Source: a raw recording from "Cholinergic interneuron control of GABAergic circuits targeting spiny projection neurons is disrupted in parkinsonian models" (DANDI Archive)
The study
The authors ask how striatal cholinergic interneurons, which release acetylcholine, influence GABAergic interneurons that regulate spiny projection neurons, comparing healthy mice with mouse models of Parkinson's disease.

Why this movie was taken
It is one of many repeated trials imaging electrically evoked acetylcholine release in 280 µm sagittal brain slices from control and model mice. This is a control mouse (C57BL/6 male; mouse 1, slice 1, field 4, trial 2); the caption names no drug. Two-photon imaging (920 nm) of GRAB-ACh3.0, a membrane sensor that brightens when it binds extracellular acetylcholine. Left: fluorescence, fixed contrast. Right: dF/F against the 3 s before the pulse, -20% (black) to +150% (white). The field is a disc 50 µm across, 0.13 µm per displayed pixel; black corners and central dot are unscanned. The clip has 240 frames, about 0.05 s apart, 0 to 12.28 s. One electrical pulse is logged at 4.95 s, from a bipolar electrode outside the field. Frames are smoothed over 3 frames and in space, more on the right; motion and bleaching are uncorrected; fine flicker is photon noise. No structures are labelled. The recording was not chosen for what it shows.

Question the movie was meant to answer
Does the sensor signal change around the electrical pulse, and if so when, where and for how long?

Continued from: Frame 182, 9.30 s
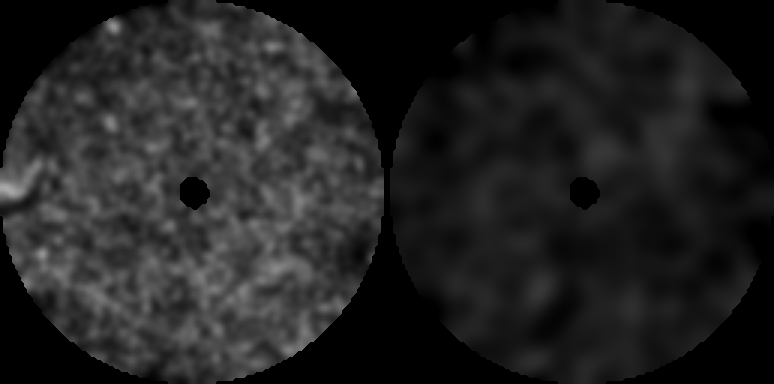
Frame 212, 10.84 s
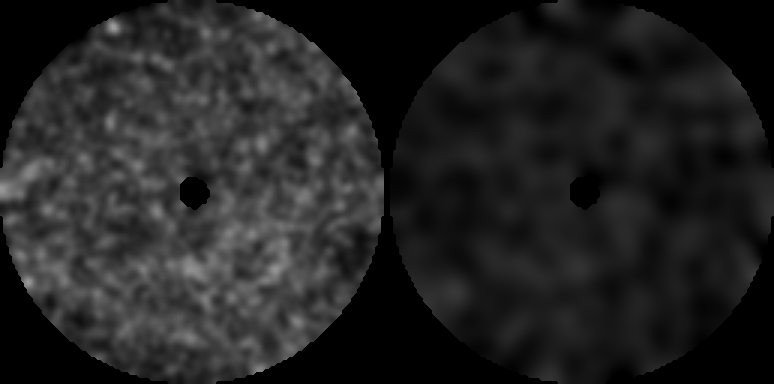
The striatal tissue stays at rest through 5.89 s after the pulse, and the cholinergic axons show no further tissue-wide release. The sensor holds about 4% below its reference level, with almost no further fall within this stretch. That plateau gives no sign that acetylcholine tone is drifting, though slow bleaching could mask a small change. Even a brief synchronous release should have left a visible afterglow, given the roughly 0.3 s early decay of the evoked signal.

One patch in the upper neuropil reaches perhaps 20-25% dF/F at 10.58 s, near a small raw spot that recurs in earlier frames, and is gone by 10.84 s. A few varicosities releasing spontaneously could do this, but a single brief appearance this close to the flicker is more likely noise.

The edge strand shows no dF/F surge, and it and the dark gap stay in place.

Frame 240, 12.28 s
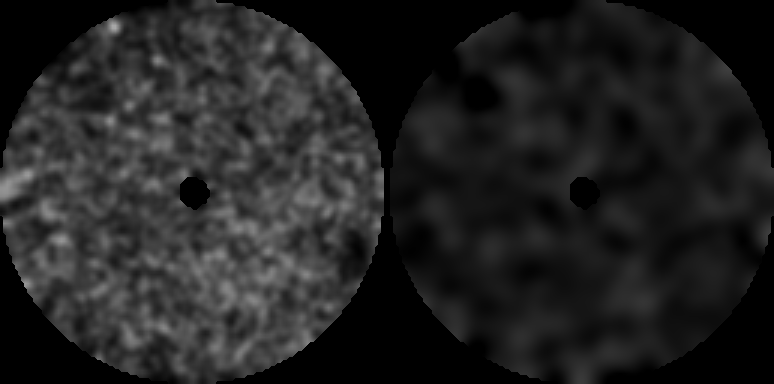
The striatal tissue stays at rest to the end of the recording, 7.33 s after the pulse, and the cholinergic axons show no further tissue-wide release. The sensor sits about 5% below its reference level, perhaps a percent lower than at 10.84 s, so any lasting change in acetylcholine tone is too small to separate from slow bleaching.

A small dark patch in the upper neuropil falls to -20% dF/F or lower at 12.28 s, and raw fluorescence dims there too. Dim spots appear near it earlier but not in the same place, so noise is likelier than a local loss of acetylcholine. The edge strand and dark gap remain.

Overall, this trial shows one field-wide acetylcholine transient, peaking about 0.1 s after the pulse, halving within a further quarter second and largely gone within 1.5 s. Its fading was slowest in the lower neuropil. Without drugs, the movie cannot tell direct axon activation from nearby inputs exciting the interneurons, nor show how GABAergic interneurons responded.

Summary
Cholinergic interneurons spread dense, varicose axons through the striatum, and cholinesterase rapidly clears the acetylcholine they release. Here the tissue stays at rest until about 4.8 s, with no release above the noise and only a slow, bleaching-like slide. Around the 4.95 s pulse the sensor brightens across the neuropil. The rise is first seen at 4.88 s because frame averaging blends in post-pulse signal. It is steep at 4.93-4.98 s and peaks near 5.04 s at about 76% dF/F averaged over the field. Near-simultaneous brightening fits many varicosities releasing together better than spread from one source; the centre-first onset recurs in other recordings, so it probably reflects scan timing.

The signal then falls everywhere, to about 47% at 5.19 s, 10% at 6.01 s and 4% at 6.42 s, reaching its pre-pulse level by about 7.7 s. Cholinesterase probably cleared the acetylcholine faster than this, with sensor unbinding slowing the visible decay. No second tissue-wide release follows through 12.28 s. Known nicotinic excitation could carry the signal to GABAergic interneurons, but their activity is not shown.

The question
Yes, the sensor signal changes around the pulse, and the movie answers this clearly for this trial. The frames from 4.88 to 5.04 s show the rise, 5.09-6.42 s the decay, and 0-4.83 s and 7.76-12.28 s the quiet before and after. The response covers nearly the whole field, except for weak signal at the dark gap and the edge strand's site. It halves about 0.23 s after its peak and is largely gone within 1.5 s.

Exact onset, rise speed and release sites are only partly answered, because of averaging and noise. One undrugged trial cannot separate direct axon activation from recruited inputs, and it offers no comparison with the Parkinson's models.

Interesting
1. The decay is two-phased: a fast part with a time constant of roughly 0.2-0.3 s, then a tail of the order of a second. About 16% of the peak remains a second after it here, against about 1-8% in three other control recordings, so fixed sensor kinetics alone are an unlikely cause. Lingering acetylcholine or asynchronous release could explain it. Confidence is moderate for the tail and low for its cause. Averaging bleach-corrected trials, with and without a cholinesterase inhibitor, and measuring sensor off-rate with brief acetylcholine puffs would help.

2. The lower neuropil reaches nearly the same peak as most of the field but decays more slowly, halving in about 0.35 s rather than 0.2 s. It is brighter than the rest from 5.19 s, by about 16% dF/F at 5.39-5.55 s, and matches it by about 6.3 s. Slower clearance or longer release fits better than stronger release. Confidence is moderate that the difference is real, since no lateral drift is found, and low for its cause. Repeated trials of this field, then staining for varicosities and cholinesterase, would test it.

3. The edge strand barely responds (4.93-5.19 s), yet it keeps its raw brightness and place throughout; it only loses contrast while the neuropil around it is bright. It is probably autofluorescent or otherwise carries little working sensor, and there is no evidence that the pulse moved the tissue. Confidence is moderate. A structural second label, a second emission band for autofluorescence, or puffed acetylcholine would help.

